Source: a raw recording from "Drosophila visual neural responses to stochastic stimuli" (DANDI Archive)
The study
The authors image neurons of the motion-detection circuit in the optic lobe of living fruit flies during visual stimulation, and alter ion channel expression in single cell types to ask how the timing of inputs to the direction-selective T4 (light edges) and T5 (dark edges) cells sets the speed tuning of motion detection. T4 receives excitation from Mi1 and Tm3 and inhibition from Mi4 and CT1.

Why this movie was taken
It is one of many recordings, from a female that, going by its label (T4T5_GC6f_Mi1), is a genetic control carrying the Mi1 driver with no manipulation. Two-photon imaging (930 nm) of T4 and T5 with GCaMP6f, brighter when calcium rises. Left: fluorescence, fixed contrast. Right: dF/F against each pixel's 25th percentile in this clip, black -41.9%, white +601.5%. The clip covers 0 to 59.69 s (raw frames 1-780 of 11199; 4 averaged per frame, about 0.31 s each, assuming 13 Hz). Stimulus content and times are not stored. Frames appear already motion-corrected, so black margins and jumps can occur; horizontal stripes or uniform flicker are probably stray stimulus light. Scale not recorded; orientation may be rotated or mirrored.

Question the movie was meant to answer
When, where and how strongly does T4 and T5 calcium fluorescence change, if at all, during a session with visual stimuli in a control fly?

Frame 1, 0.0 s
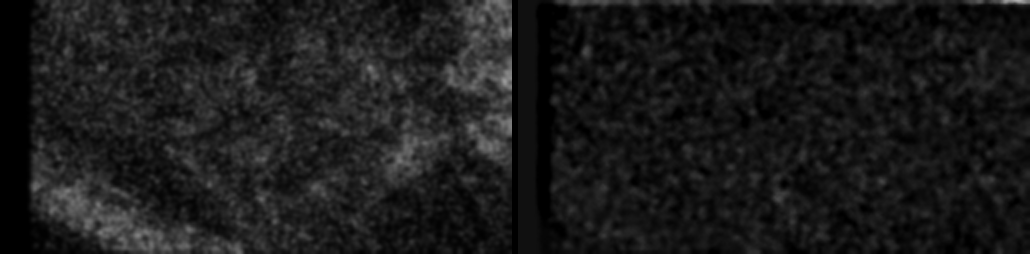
T4 and T5 neurons here sit near their resting calcium level. Their GCaMP6f fluorescence is dim but outlines the neuropil, and dF/F shows only fine grain, with no patch or layer standing out even in the close-up. The bright line along the top edge is probably a motion-correction margin. Rest here means each pixel's own low level in this clip, so it doesn't prove that the cells are silent or that the screen is blank.

T4 dendrites lie in medulla layer 10 and T5 dendrites in the first lobula layer. Both send axons to the lobula plate, where four layers each receive the subtypes tuned to one of four directions. The broad, mottled area is probably lobula plate terminals, and the brighter band at the lower left and the patches at the right may be dendritic layers or cell bodies, but one frame cannot settle this.

From other work, T4 compares Mi1 and Tm3 excitation with Mi4 and CT1 inhibition from neighbouring points in visual space, so the relative timing of these inputs sets its preferred direction and speed. T5 makes a similar comparison for dark edges. With Mi1 apparently unmanipulated, this control should show how intact T4 and T5 respond, as local calcium rises when edges move in their preferred direction through their receptive fields.

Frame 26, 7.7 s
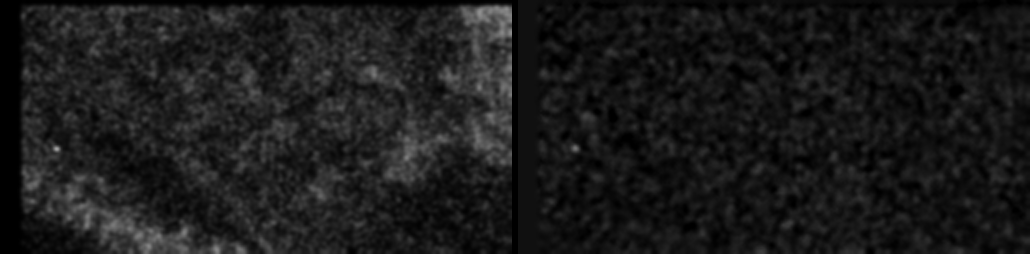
T4 and T5 stay near baseline calcium through these first 7.7 s, with no layer of the neuropil brightening as a unit. The oblique band and the bright patches on the opposite side persist while dF/F stays at grain level. Their brightness therefore more likely reflects the density of labelled processes, or resting GCaMP6f fluorescence, than ongoing responses.

The one candidate for activity is a thin, short streak low in the central neuropil. It is barely above grain at first, clearest at 1.5-1.8 s, weaker at 2.5 s and lost in the grain afterwards. Its recurrence at one place hints at a weak calcium rise in a single neurite or terminal, but tissue drifting through focus could do the same. The pinpoint at 7.7 s appears in only one frame, so it is probably noise.

This quiet fits a blank or static screen, but also motion in non-preferred directions or outside these cells' receptive fields.

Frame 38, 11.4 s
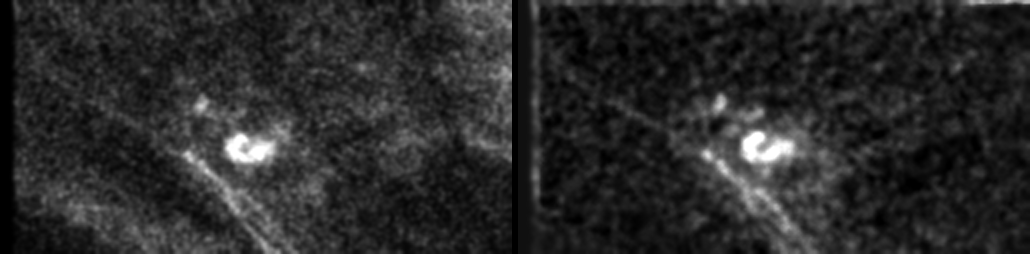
A few T4 or T5 processes now appear to show strong local calcium rises, while the rest of the population stays near baseline. A branched streak brightens faintly at 8.3 s and fades. Two patches follow at 9.5-10.2 s, one in the oblique band and one in the neuropil across from it, then a cluster appears lower down at 10.8 s. By 11.4 s a hooked, compact structure reaches the top of the dF/F scale, about sixfold above baseline, with thin parallel neurites and smaller spots nearby.

Small, successive sites would fit retinotopic cells activated as a stimulus visits different points in visual space, but the stimulus is unknown. The hook is probably the terminal arbor of one or a few cells, and the thin lines axons.

The margins and the far-side patch also shift at 11.4 s, so a focus change may contribute, though displacement of the dim structures seen earlier cannot easily explain the hook's brightness.

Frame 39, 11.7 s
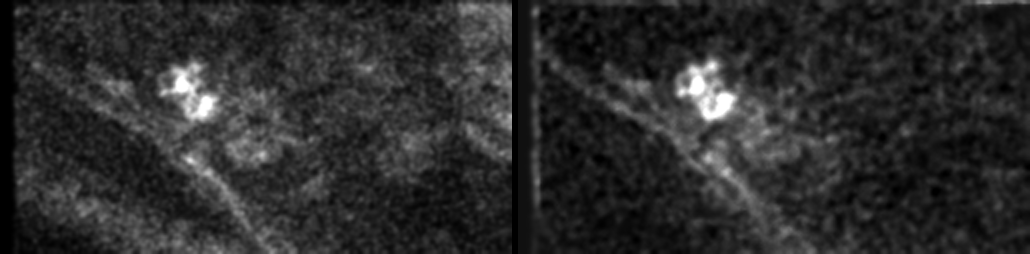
The calcium rise has passed to neighbouring T4 or T5 processes. Within one 0.3 s step, the hooked arbor falls from the top of the dF/F scale to a faint, mottled patch, while a two-lobed cluster next to it saturates where only a small spot had been bright. The longer oblique neurites stay in register as different stretches light up, and the old arbor remains faintly visible in place, so bulk sideways tissue movement is an unlikely cause. The hook's fall is quick for GCaMP6f, so a small focus change may add to it.

With the lower cluster at 10.8 s, activity appears to advance along the neuropil. That fits successive retinotopic terminals responding as an edge crosses adjacent receptive fields, though stimulus timing is unknown. The neurites now brighten farther along the oblique tract, probably axons supplying the newly active arbors. Each lobe may be one cell's terminal, but overlapping arbors cannot be separated here.

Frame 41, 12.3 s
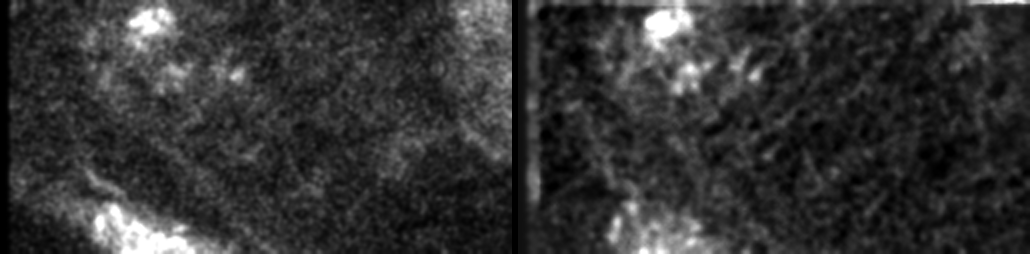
T4 or T5 activity keeps moving from one set of processes to the next along the neuropil. Of the two neighbouring lobes, the one nearer the border of the imaged field saturates at 12.0 s as the other fades. By 12.3 s it has broken into dim spots, and a third cluster, a faint pair of spots 0.3 s earlier, saturates beyond it. The far-side patch hardly shifts, so these are probably separate arbors lighting in turn, roughly one per 0.3 s, as an edge crosses adjacent receptive fields. The oblique tract dims as well, consistent with axons of the earlier arbors falling quiet, although refocusing may contribute.

The oblique band now responds strongly too, first at one spot, then over a longer stretch with a neurite leading out of it. Its dF/F looks modest beside its raw brightness because its resting fluorescence is high. This makes a layer of active processes, probably dendrites, likelier than cell bodies. It lights after the first arbors, so it may belong to different cells from those.

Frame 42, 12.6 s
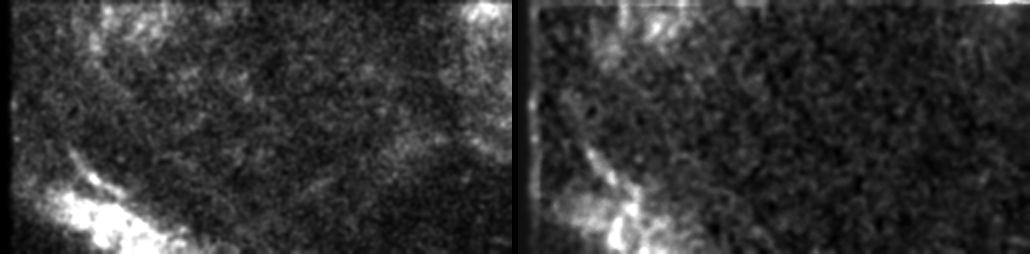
Calcium now rises most strongly in the oblique band, while the terminal arbors subside. The cluster that saturated at 12.3 s has broken into dimmer spots, and the two spots beside it are gone. A mottled patch beyond it lies still closer to the corner of the imaged field, so the wave of arbor activity moves on but no longer adds a saturated arbor. It may simply be leaving the field.

In the band, active processes spread toward the border of the field, and the neurite leading out of it brightens along its length in a few beads. The junction spots hold their positions as they brighten, so sideways movement is unlikely to explain this, although a focus shift may have brought more of the neurite into view.

The neurite is probably an axon, or the stalk joining axon and dendrite, carrying calcium signals alongside active dendrites. The spread within the band would fit a stimulus reaching neighbouring retinotopic columns. No continuous link to the lit arbors is visible, so the band's cells need not be the ones that lit earlier.

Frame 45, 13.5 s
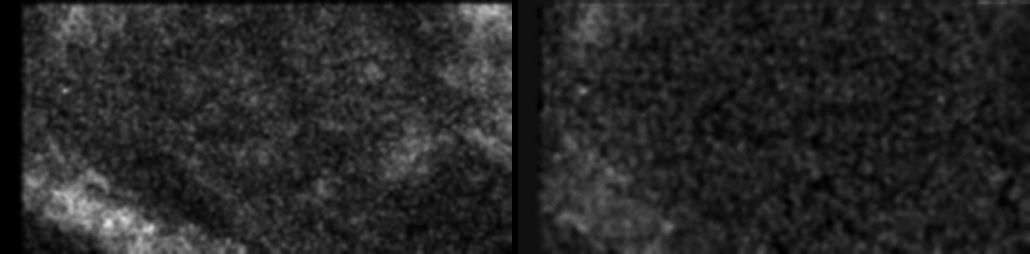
T4 or T5 processes are now returning toward resting calcium, ending the burst whose arbor sequence began at 10.8 s after weak activity from 9.5 s. The saturated spots at the neurite's junction with the oblique band are gone by 12.9 s, while the part of the band nearer the border of the imaged field stays active, then dims at 13.2 s and keeps only weak signal at 13.5 s. From 12.9 s the band's calcium signal roughly halves every 0.3 s, which fits GCaMP6f decay as calcium is cleared, probably after an edge has passed or stopped. The terminal arbors fade too.

A second thin neurite appears beside the first at 12.9 s, offset from it, and shows over a longer stretch at 13.2 s, so the earlier single line was probably one of a bundle of axons. Both nearly vanish in the next 0.3 s. The widening margin shows that the tissue is moving, so loss of focus may add to that abrupt step. The band remains visible in raw fluorescence, partly as densely labelled processes at rest and partly because its calcium has not fully recovered.

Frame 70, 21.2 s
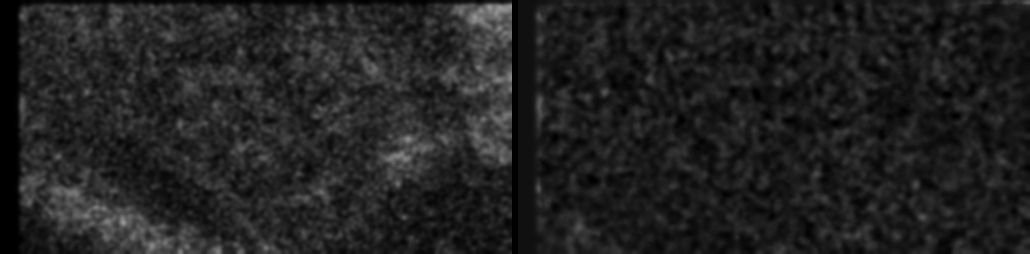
T4 and T5 have returned to resting calcium, and most of the population stays there until 21.2 s. The diffuse dF/F left over the oblique band and near the far corner at 13.5 s is gone by 14.8 s, and the band's raw fluorescence falls with it. This completes the recovery, probably as pumps and exchangers clear calcium and GCaMP6f releases it.

A uniform background nevertheless stays about a quarter above its level before the burst in typical tissue, with the same amount added to dim and bright tissue alike. That is probably stray light from a brighter screen, not calcium. If so, the first burst accompanied a dark-to-light change such as a light edge, the kind T4 prefers (PMC7069908).

One arbor in the far central neuropil responds briefly and alone. It appears as a broad mottled patch at 18.2 s, peaks at 18.5 s in a few bouton-like spots, locally more than fourfold above baseline, and fades by 19.1 s. It is probably one terminal or a few overlapping ones, because the tissue around it hardly changes. No neighbour lights in turn, so this is not another sweep. The remaining quiet fits a static screen, or motion that these cells do not prefer.

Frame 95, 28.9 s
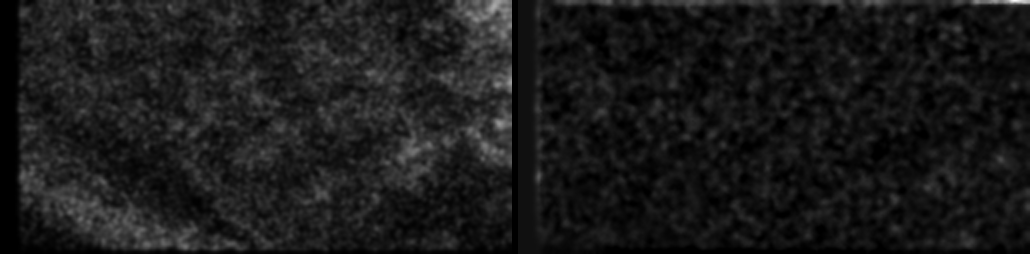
T4 or T5 arbors fire a second sweep at 22.8-24.6 s, travelling the same way as the first. A low cluster lights at 22.8-23.1 s, a partly ring-shaped arbor follows at 23.4 s, its neighbours at 23.7-24.0 s, and a last arbor at the border of the imaged field at 24.3-24.6 s. Each fades as the next rises, as expected when an edge crosses adjacent receptive fields. Several arbors lie on nearly the same track as in the first burst, so they probably belong to the same lobula plate layer.

The supply differs. Curved axons coming in from the field border brighten here, whereas the straight oblique tract dominated before, and the oblique band stays quiet. The uniform background also falls back to its lower level as the sweep ends, probably because the screen darkens. A dark edge driving T5 in this burst, after a light edge driving T4 in the first, would explain all three differences. In other work T4 axons reach the lobula plate from the medulla and T5 axons from the lobula (PMC6797552).

At 26.5-28.6 s only weak signals come and go at the band's border end, in a faint curved neurite and low on the far side, where refocusing is hard to exclude.

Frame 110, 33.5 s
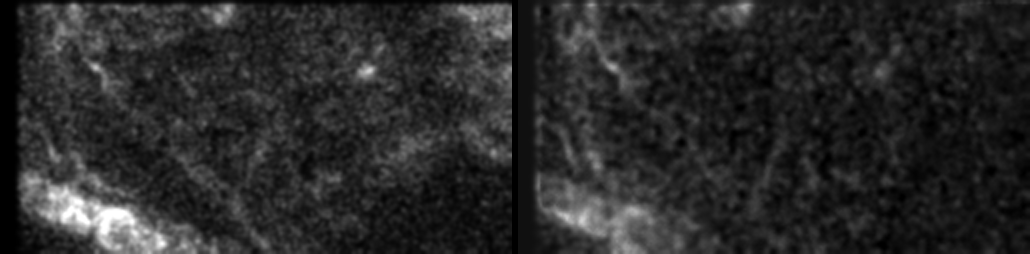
T4 or T5 processes begin a third calcium burst after 32.0 s, ending several seconds of rest, and this time the oblique band takes a leading part. At 32.6 s a long neurite in the oblique tract brightens together with a small patch at its far end, probably an axon and its terminal, while one stretch of the band begins to rise. By 33.5 s the band's activity is much stronger and has spread toward the border of the imaged field, with short neurites leading out of it. The tract has mostly dimmed, and a branched streak near the first patch and a few scattered spots are now active.

Band and tract thus overlap in time, with the tract fading first, as a stimulus reaching different retinotopic columns in turn could produce. The band's lobed, partly ring-like texture fits clustered dendrites, though cell bodies with dim nuclei remain possible. The far-side patch dims and the margin shifts, so refocusing may reveal some thin neurites, but it is unlikely to explain the band's large rise. The uniform background climbs again as the burst builds, as it did in the first burst that engaged the band.

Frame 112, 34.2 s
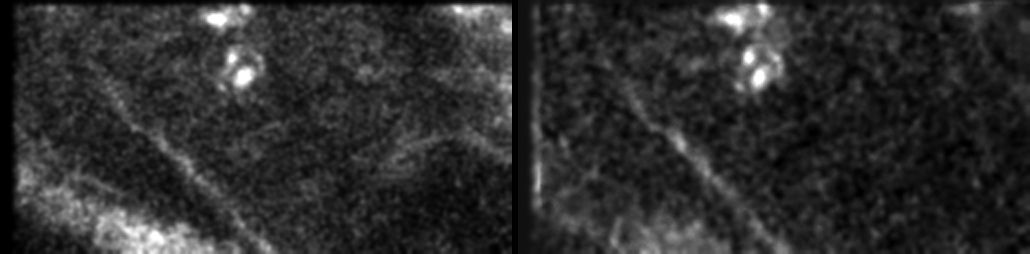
T4 or T5 calcium now passes from the oblique band to compact terminal arbors in the neuropil. A cluster at the border of the imaged field, faint at 33.5 s, saturates by 33.8 s. A neighbouring cluster saturates 0.3 s later, where the close-up had shown only grain, while the first stays bright. The second is a ring of unequal spots around a dim centre, probably boutons of one arbor or a few overlapping ones.

The oblique tract brightens again and looks thicker by 34.2 s, as if more axons have joined. The band's active stretches shift along it at 33.8 s and then dim, and the short neurites beside it vanish.

The band led this time, whereas arbors led the first burst. A lag of several tenths of a second is too long for signals travelling within one small neuron, so band and arbors probably belong largely to different cells, reached in turn by a stimulus. Margin shifts make refocusing a contributor, but the dim surroundings of the ring barely change.

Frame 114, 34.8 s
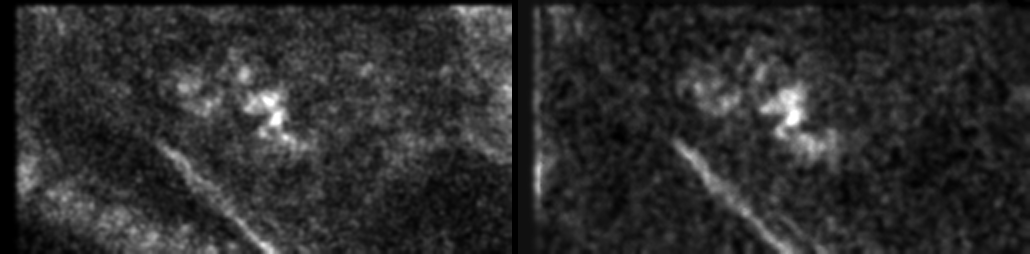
T4 or T5 activity keeps moving through the arbors, away from the border cluster. That cluster collapses to a faint spot by 34.5 s, while the ring keeps its two strongest boutons and weaker spots appear beside it. By 34.8 s the ring has mostly faded, and an irregular cluster overlapping those weaker spots nears saturation, with a mottled arbor to one side. Old and new sites overlap for a step, so this looks like neighbouring arbors recruited in turn, probably by an edge crossing adjacent receptive fields. The activity now runs away from the field border, opposite to the first two sweeps.

The axon tract peaks sharply at 34.5 s, then dims and separates into strands. Its bright part stops short of the stretch lit at 34.2 s, so a different axon in the bundle has probably become active, leaving the focal plane where it ends. It may supply an arbor lit here, but no connection is visible, and refocusing may contribute.

The oblique band continues to subside.

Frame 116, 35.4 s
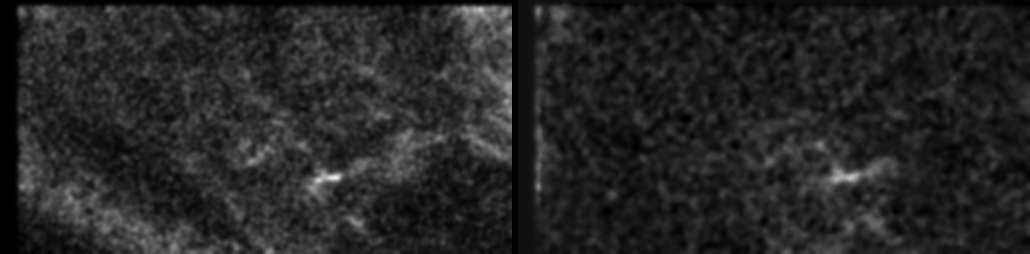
T4 or T5 activity takes another step away from the first cluster of this burst, then weakens. By 35.1 s the irregular cluster that was near saturation has broken into dim spots, while a compact, L-shaped group of probable boutons brightens farther along, where there had been little signal. By 35.4 s the earlier arbors are at grain level and the new group has shrunk to one short, bright process with a faint extension and a weak patch beyond it. This completes a sweep in the reverse direction to the first two, on a parallel track about one arbor's width farther from the oblique tract. Adjacent lobula plate layers 1 and 2, and likewise 3 and 4, hold terminals tuned to opposite directions (PMC5582866), so an edge moving the opposite way has probably driven cells of the neighbouring layer.

The oblique axon tract fades over the same 0.6 s, consistent with axons falling quiet along with the arbors. However, a far-side strand sharpens in raw fluorescence with almost no dF/F, probably resting tissue returning to focus. Refocusing may therefore hasten these declines, but it is less likely to explain the stepwise order.

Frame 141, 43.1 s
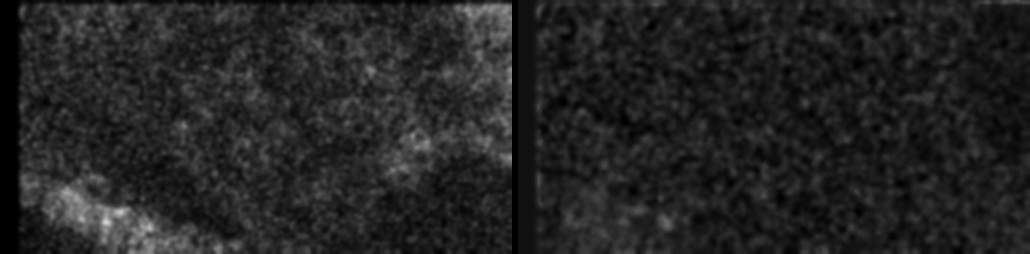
T4 and T5 arbors return to rest by 35.7 s, but the oblique band responds twice more without a sweep. At 36.3-37.8 s its end at the border of the imaged field brightens, strongest at 36.6-36.9 s, with several short parallel neurites in the corner above it. This is probably a local response in band processes, although dF/F right at the margin is inflated by low baselines there, so its saturation overstates the size.

From 40.6 s a longer stretch of the band brightens gradually and peaks at 42.2 s, when its mean raw fluorescence is about 50% higher and its brightest spots are more than twofold above baseline, then partly falls by 43.1 s. The uniform background is steady then, so stray light does not explain it. A weak, asynchronous calcium rise in the band is likely, though a focus shift into dense labelling may contribute. A short far-side process also lights briefly at 40.9-41.5 s. No arbor or tract axon joins in.

The background has meanwhile settled at its higher level, as after the first burst, so the third burst too probably accompanied brightening of the screen.

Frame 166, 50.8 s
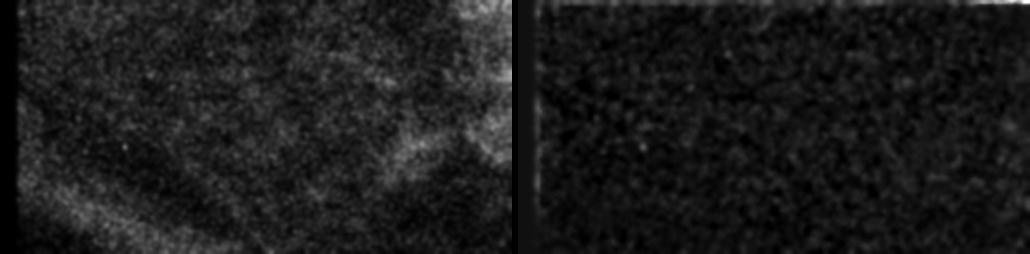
T4 or T5 arbors fire a fourth sweep at 45.5-47.7 s, with little activity on either side. Spots at the border of the imaged field light first at 45.8 s and a cluster just inside it at 46.2 s. A crescent-shaped process saturates at 46.5-46.8 s, and weaker spots then carry the activity to the lower neuropil by 47.4 s. This repeats the direction and the parallel track of the third burst, so the same lobula plate layer is probably responding.

As in the second burst, curved axons coming in from the field border brighten, at 46.8-47.1 s, and the straight tract does not. The oblique band rises only weakly, near its border end at 47.1 s. The uniform background drops to its lower level by 49 s, probably as the screen darkens. A dark edge driving T5 in the second and fourth bursts, and a light edge driving T4 in the first and third, fits this alternation. The band would then probably be T4 dendrites in the medulla, though nothing here labels the two cell types.

The four sweeps have followed one another at about 11-12 s, which suggests a repeating stimulus that reversed direction after two sweeps. By 48.3 s calcium is near rest, fitting GCaMP6f decay.

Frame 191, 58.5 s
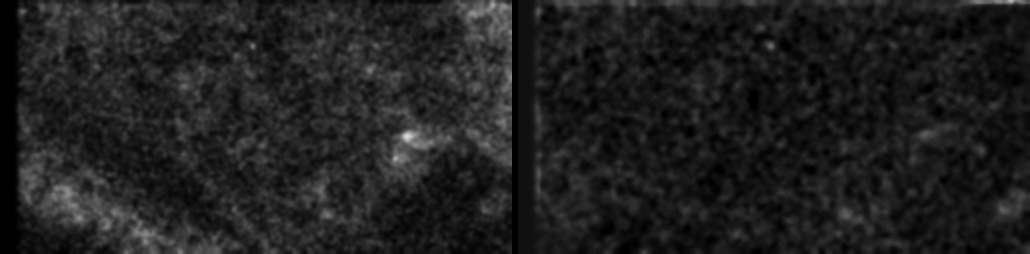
T4 and T5 stay at resting calcium from 50.8 to 56.0 s, then show weak, scattered changes. At 56.9-57.2 s the oblique tract's parallel axons sharpen in raw fluorescence while dF/F along them rises little. Tissue near the field border brightens at the same moment as the margin, and the uniform background climbs again, so refocusing and stray light from a brightening screen explain much of this.

By 58.5 s the tract has faded again, and a small hooked process in the far-side patch stands out with modest dF/F, alongside faint patches nearby and weak signal at the oblique band's border end. A local calcium rise in a few processes is plausible, because the hook is compact and has brightened steadily since 57.5 s. However, neighbouring far-side tissue dims, so a focus change could also reveal it.

The four earlier sweeps began about 11-12 s apart. No strong arbor activity has appeared by 58.5 s, about 13 s after the fourth began, although the climbing background suggests that the next stimulus is already moving.

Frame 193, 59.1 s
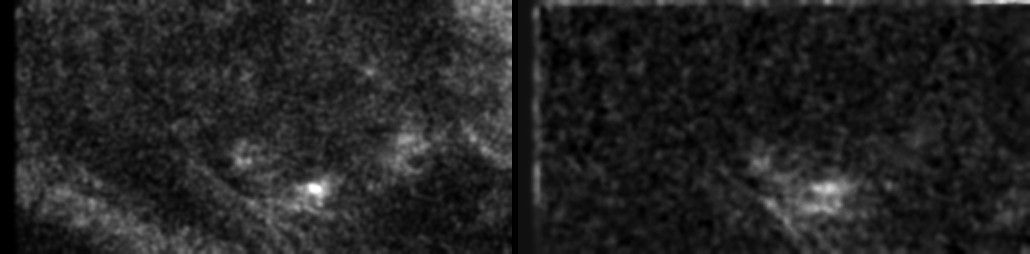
T4 or T5 processes start a fifth calcium burst, in the arbors of the lower central neuropil where the first burst's sweep began. A probable bouton, one of the faint patches at 58.5 s, brightens in place by 58.8 s, with weaker spots around it. By 59.1 s the strongest signal has moved to its neighbours, forming a broken ring around a dim centre, and a separate small patch lights closer to the oblique tract. At least one axon of the straight tract now rises in dF/F too, unlike at 57.2 s, when the tract mostly sharpened in raw fluorescence.

The arbors probably belong to one or several adjacent cells being driven by a stimulus. A margin shift at 59.1 s could explain part of the apparent movement within the cluster, but not the new calcium signal. The far-side hook fades and the oblique band stays quiet.

The burst begins 48 s after the first one, about four of the intervals separating the earlier sweeps. With the background rising again, this looks like the first stimulus returning.

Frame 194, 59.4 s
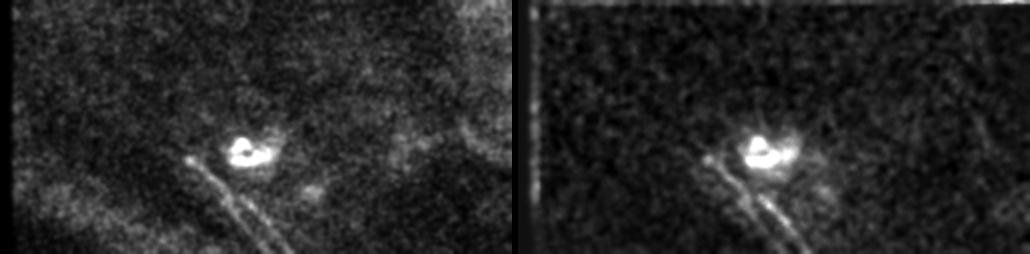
T4 or T5 calcium jumps within 0.3 s from the broken ring of probable boutons to the arbor beside the oblique tract. The small patch there, faint at 59.1 s, now saturates as a few fused boutons around a dim gap, with a weaker lobe on one side, while the old ring drops to one dim spot. This is the same hooked arbor, in the same place and with the same lit axons beside it, that saturated at 11.4 s, so a stimulus has probably reached the same cells again. The arbor rises where signal had already begun, as expected for a neighbouring terminal recruited in turn by an edge crossing adjacent receptive fields.

Two tract axons now brighten in dF/F as well as raw fluorescence, one visible as far as a small bead that may be a varicosity on a longer axon, the other pointing toward the arbor without visibly reaching it. They probably carry activity to terminals here, perhaps partly out of plane. The oblique band stays quiet. The far-side patch dims and the margin shifts slightly, so refocusing may sharpen the axons and hasten the ring's fade, but it is unlikely to explain the arbor's large rise.

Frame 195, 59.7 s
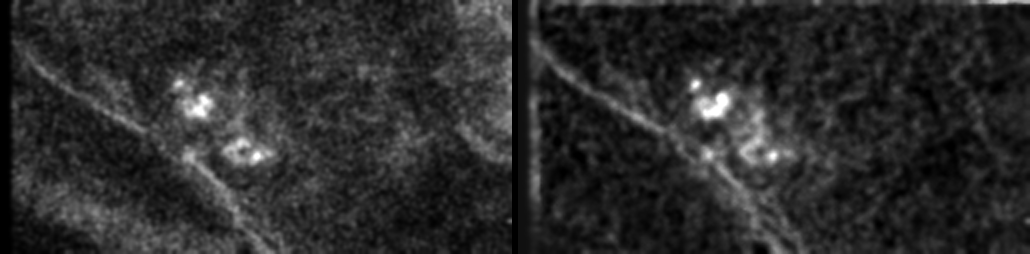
T4 or T5 calcium takes another step along the neuropil, continuing in the direction it took from the broken ring. A compact cluster of probable boutons, with a separate spot beside it, saturates where there was only grain 0.3 s ago. The arbor beside the tract falls to a dim, broken outline with one strong bouton. Because the old arbor stays recognisable in place, this is probably recruitment of a neighbouring retinotopic terminal, as an edge crossing adjacent receptive fields would cause. The step retraces the one from 11.4 to 11.7 s, with the same arbors in the same order and at nearly the same pace. This repeatability argues for a repeated stimulus rather than spontaneous activity or chance refocusing.

A long axon now shows in both raw fluorescence and dF/F from the field border to the tract, nearly in line with the bead. The oblique band and far-side patch sharpen in raw fluorescence with little dF/F, so refocusing probably helps reveal the axon and may hasten the arbor's drop. In the first burst the band lit strongly only one or two steps later, so its quiet here does not yet mark a difference. The clip ends with this burst still under way.

